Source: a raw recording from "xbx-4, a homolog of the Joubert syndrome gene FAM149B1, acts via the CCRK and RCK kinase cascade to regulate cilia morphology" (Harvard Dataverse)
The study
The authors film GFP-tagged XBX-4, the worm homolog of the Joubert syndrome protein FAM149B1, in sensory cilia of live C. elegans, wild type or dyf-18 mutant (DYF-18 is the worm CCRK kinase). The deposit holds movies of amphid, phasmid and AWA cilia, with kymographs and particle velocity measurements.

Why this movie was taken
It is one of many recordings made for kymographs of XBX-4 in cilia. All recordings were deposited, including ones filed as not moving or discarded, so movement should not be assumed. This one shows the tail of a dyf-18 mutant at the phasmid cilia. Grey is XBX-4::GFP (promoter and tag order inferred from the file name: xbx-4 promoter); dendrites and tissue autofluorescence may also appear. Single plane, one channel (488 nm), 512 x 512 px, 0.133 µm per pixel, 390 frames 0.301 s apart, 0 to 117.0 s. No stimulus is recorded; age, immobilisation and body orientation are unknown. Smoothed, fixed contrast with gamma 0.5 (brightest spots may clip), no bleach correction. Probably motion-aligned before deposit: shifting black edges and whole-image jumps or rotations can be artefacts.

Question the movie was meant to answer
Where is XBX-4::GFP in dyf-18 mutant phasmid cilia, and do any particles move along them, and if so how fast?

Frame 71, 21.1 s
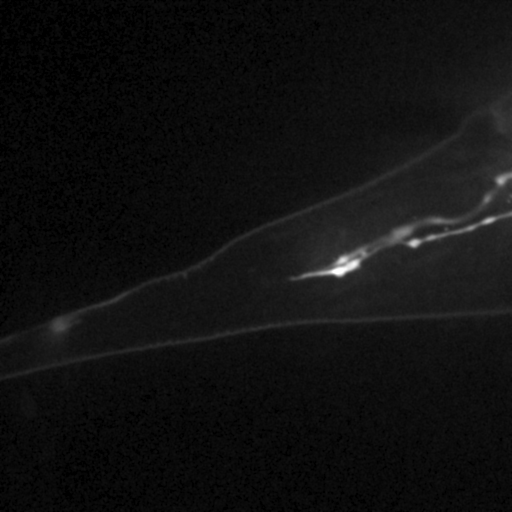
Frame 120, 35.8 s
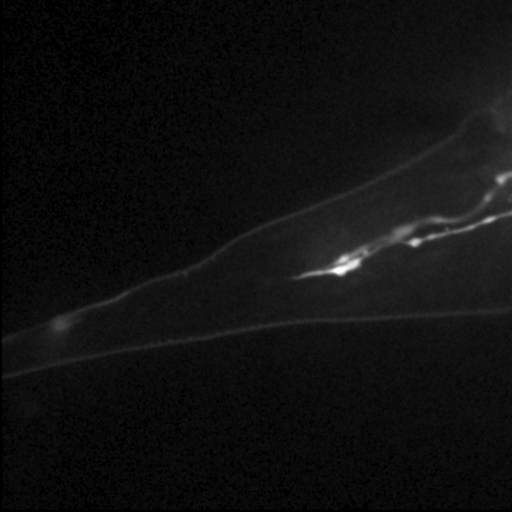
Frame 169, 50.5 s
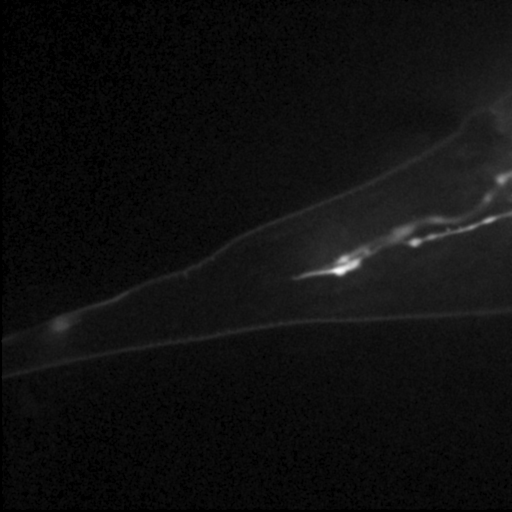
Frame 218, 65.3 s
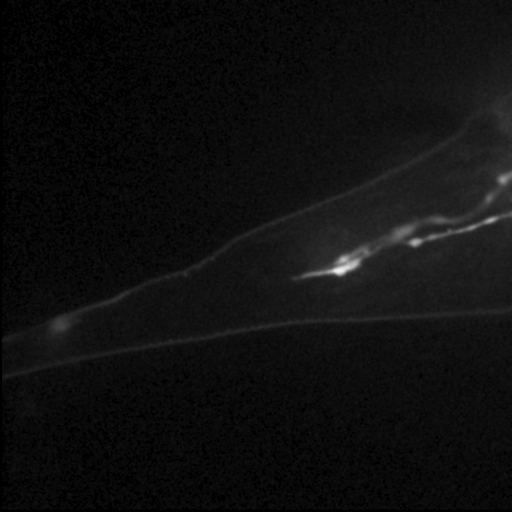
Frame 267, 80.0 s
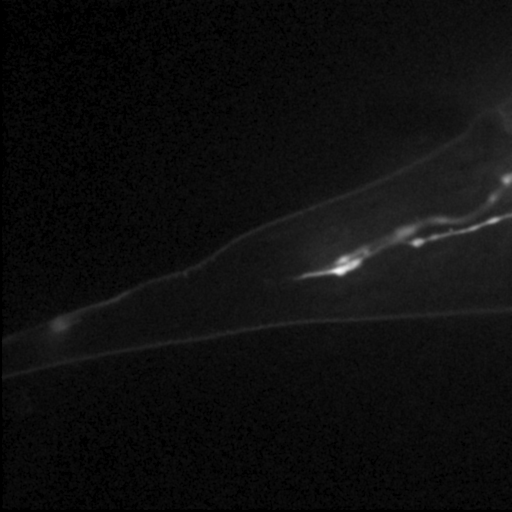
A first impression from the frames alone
Particles slow toward the tip, the reverse of the usual IFT speed-up. Seen, per the notes: tipward XBX-4 moves at roughly 0.3 µm/s near the accumulations but about 0.1 to 0.2 µm/s in the far half. Established: wild-type trains speed up in the distal segment, where the fast kinesin-2 OSM-3 works alone. Inference: the handover to OSM-3 may fail here, the distal tracks may be abnormal, or XBX-4 may leave trains and spread by diffusion. This is a different claim from overall slowness and would point to a position-dependent defect.

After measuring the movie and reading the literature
Slowing toward cilium tip: one movie, not repeated
In one mutant worm the tagged protein moves on average about a third slower further out along the cilium, but its individual particles disagree and another mutant worm shows the opposite average, so the slowing cannot be called an effect of the mutation.

Tests that would decide the cause come first: no z-stack, no motor label and no scorable wild-type gradient exist here, and the source paper could not be opened. The repeat test that could be run came out against the claim.

Phasmid cilia lie in the worm's tail, and cargo rides from base to tip on slow kinesin-II, then fast OSM-3, so wild-type trains usually speed up. The first reader saw the opposite for XBX-4::GFP in a dyf-18 mutant and proposed a failed handover.

Tipward movement is real: kymographs show repeated streaks leaving the bright base. Averaged over the main movie, speed is about 0.31-0.33 µm/s just beyond the base and 0.22 µm/s some 1.6 µm further, a ratio of 0.67 (5-95% 0.52-0.80). The result survives shifting the traced path, and constant-speed simulations reached the matching ratio in 0 of 40 runs. Constant image width argues against strong tilt. The authors' alignment could shift the image, but residual movement is about one pixel and no frames are repeated consecutively. Averaging matters more: the mean weights bright streaks most.

Single particles are mixed. Of nine scored automatically, five slow and three speed up; with another pivot, five of seven slow and one speeds up. The best hand traces include slowing, flat and accelerating streaks. The last third of the movie shows no slowing. Nearer the tip, the quoted 0.1 µm/s cannot be measured.

Other animals do not repeat it. In dyf-18 movie 154 the mean rises outward from 0.17 to 0.22-0.31 µm/s, although only four or five events were scorable, one of them slower, and two hand traces there slow. Movie 190 is inconsistent, with four of seven events slower on one cilium and one of seven on the other; movie 155 has three of seven. So the mean trend appears in one of four dyf-18 movies. Two wild-type movies show faster mid-cilium motion, about 0.8-1.25 µm/s, at low contrast.

I conclude (inference) that variation among particles and cilia is the likeliest source, and that a handover defect of the genotype is not supported. Local unloading or queuing, two overlapping cilia, and tilt stay possible for this one cilium. The nearest paper opened, PMC11043347, plots rising motor speed along wild-type cilia; what is left as new is one unrepeated mean slowing, hence the low score.

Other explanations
(a) Local cause in this cilium, such as queuing or unloading before the main signal ends (about 20%). For: the slow zone s=3-3.6 lies just before half-maximal brightness near s=2.6. Against: 3 of 9 events are faster there; no such zone in 154. 
(b) Two overlapping phasmid cilia of different speed or length (about 10%). For: brightness steps down at s=3-2 with a dim extension. Against: streaks A and C bend singly; path shifts give the same speeds. Not modelled in the simulation. 
(c) Tilt/foreshortening (about 7%). A ratio of 0.67 needs about 48 degrees. Against: constant width, mixed streaks. The decisive test, a z-stack, does not exist. 
(d) Genotype-wide failure of the OSM-3 handover (about 3%). Against: 0 of 3 repeats. The deciding tests, motor reporters and a wild-type gradient, could not be run. 
(e) Fading streaks: unlikely to give the mean slowing at s>=3.3 (0 of 40 simulations); it does undermine values at s<3.

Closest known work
Nearest opened: PMC11043347 (passages). Same: speed plotted against position in C. elegans cilia, where wild-type kinesin-II rises from about 0.1 to 0.35 µm/s across the transition zone and more after it. Differs: wild type, motors not XBX-4, opposite gradient. Left as new: a mean tipward slowing of XBX-4 in one dyf-18 cilium, unrepeated. 
PMC9454703 (passages), review: OSM-3 gradually replaces kinesin-II and trains speed up; DYF-5/DYF-18 loss gives longer cilia. No tipward slowing in the passages read. 
PMC11217292 (passages): DYF-5 loss suppresses hyperactive OSM-3; middle and distal speeds of OSM-3 mutants. No dyf-18 or XBX-4 transport in the passages read. 
PMC9391949 (passages): DYF-18/DYF-5/CDKL-1 and length; no transport speeds in the passages read. 
PMC13126320 (passages): xbx-4 behaviour. 
Not readable: PMC1855366, Burghoorn 2007 on dyf-5 and kinesin-2 speed (title), and Yi 2018 on DYF-5/DYF-18 and kinesin-2 motility (reference only). Either may hold the related data.

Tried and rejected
Could not be run: z-stack tilt correction, OSM-3 and kinesin-II reporters, wild-type gradient (low contrast; first stacks hit the 1 µm/s limit in a check, redone on a faster grid in a check, where tipward power clearly exceeds baseward only at about s=3.5-4.5). 
First-pass lags in 190 were dominated by whole-row brightness changes on both cilia near the tip; there one cilium rose 0.24, 0.27, 0.37 outward. After row-mean subtraction it was 0.22 at s=4.3 to 2.8, then 0.25-0.40 (frames 60-178); other segments were erratic. 
Brightness jumps near frames 20, 148, 273, 311 and 319 in the main movie were treated as breakpoints. Detrending, row-median subtraction and clipping were applied before all speed fits; removing the row mean instead left the main result unchanged. The streak-level simulation crashed; only the mean-speed simulation ran, so single-streak ratios have no noise null. The duplicate-frame check failed in a check and was done in a check. Saturation was seen only in early frames.

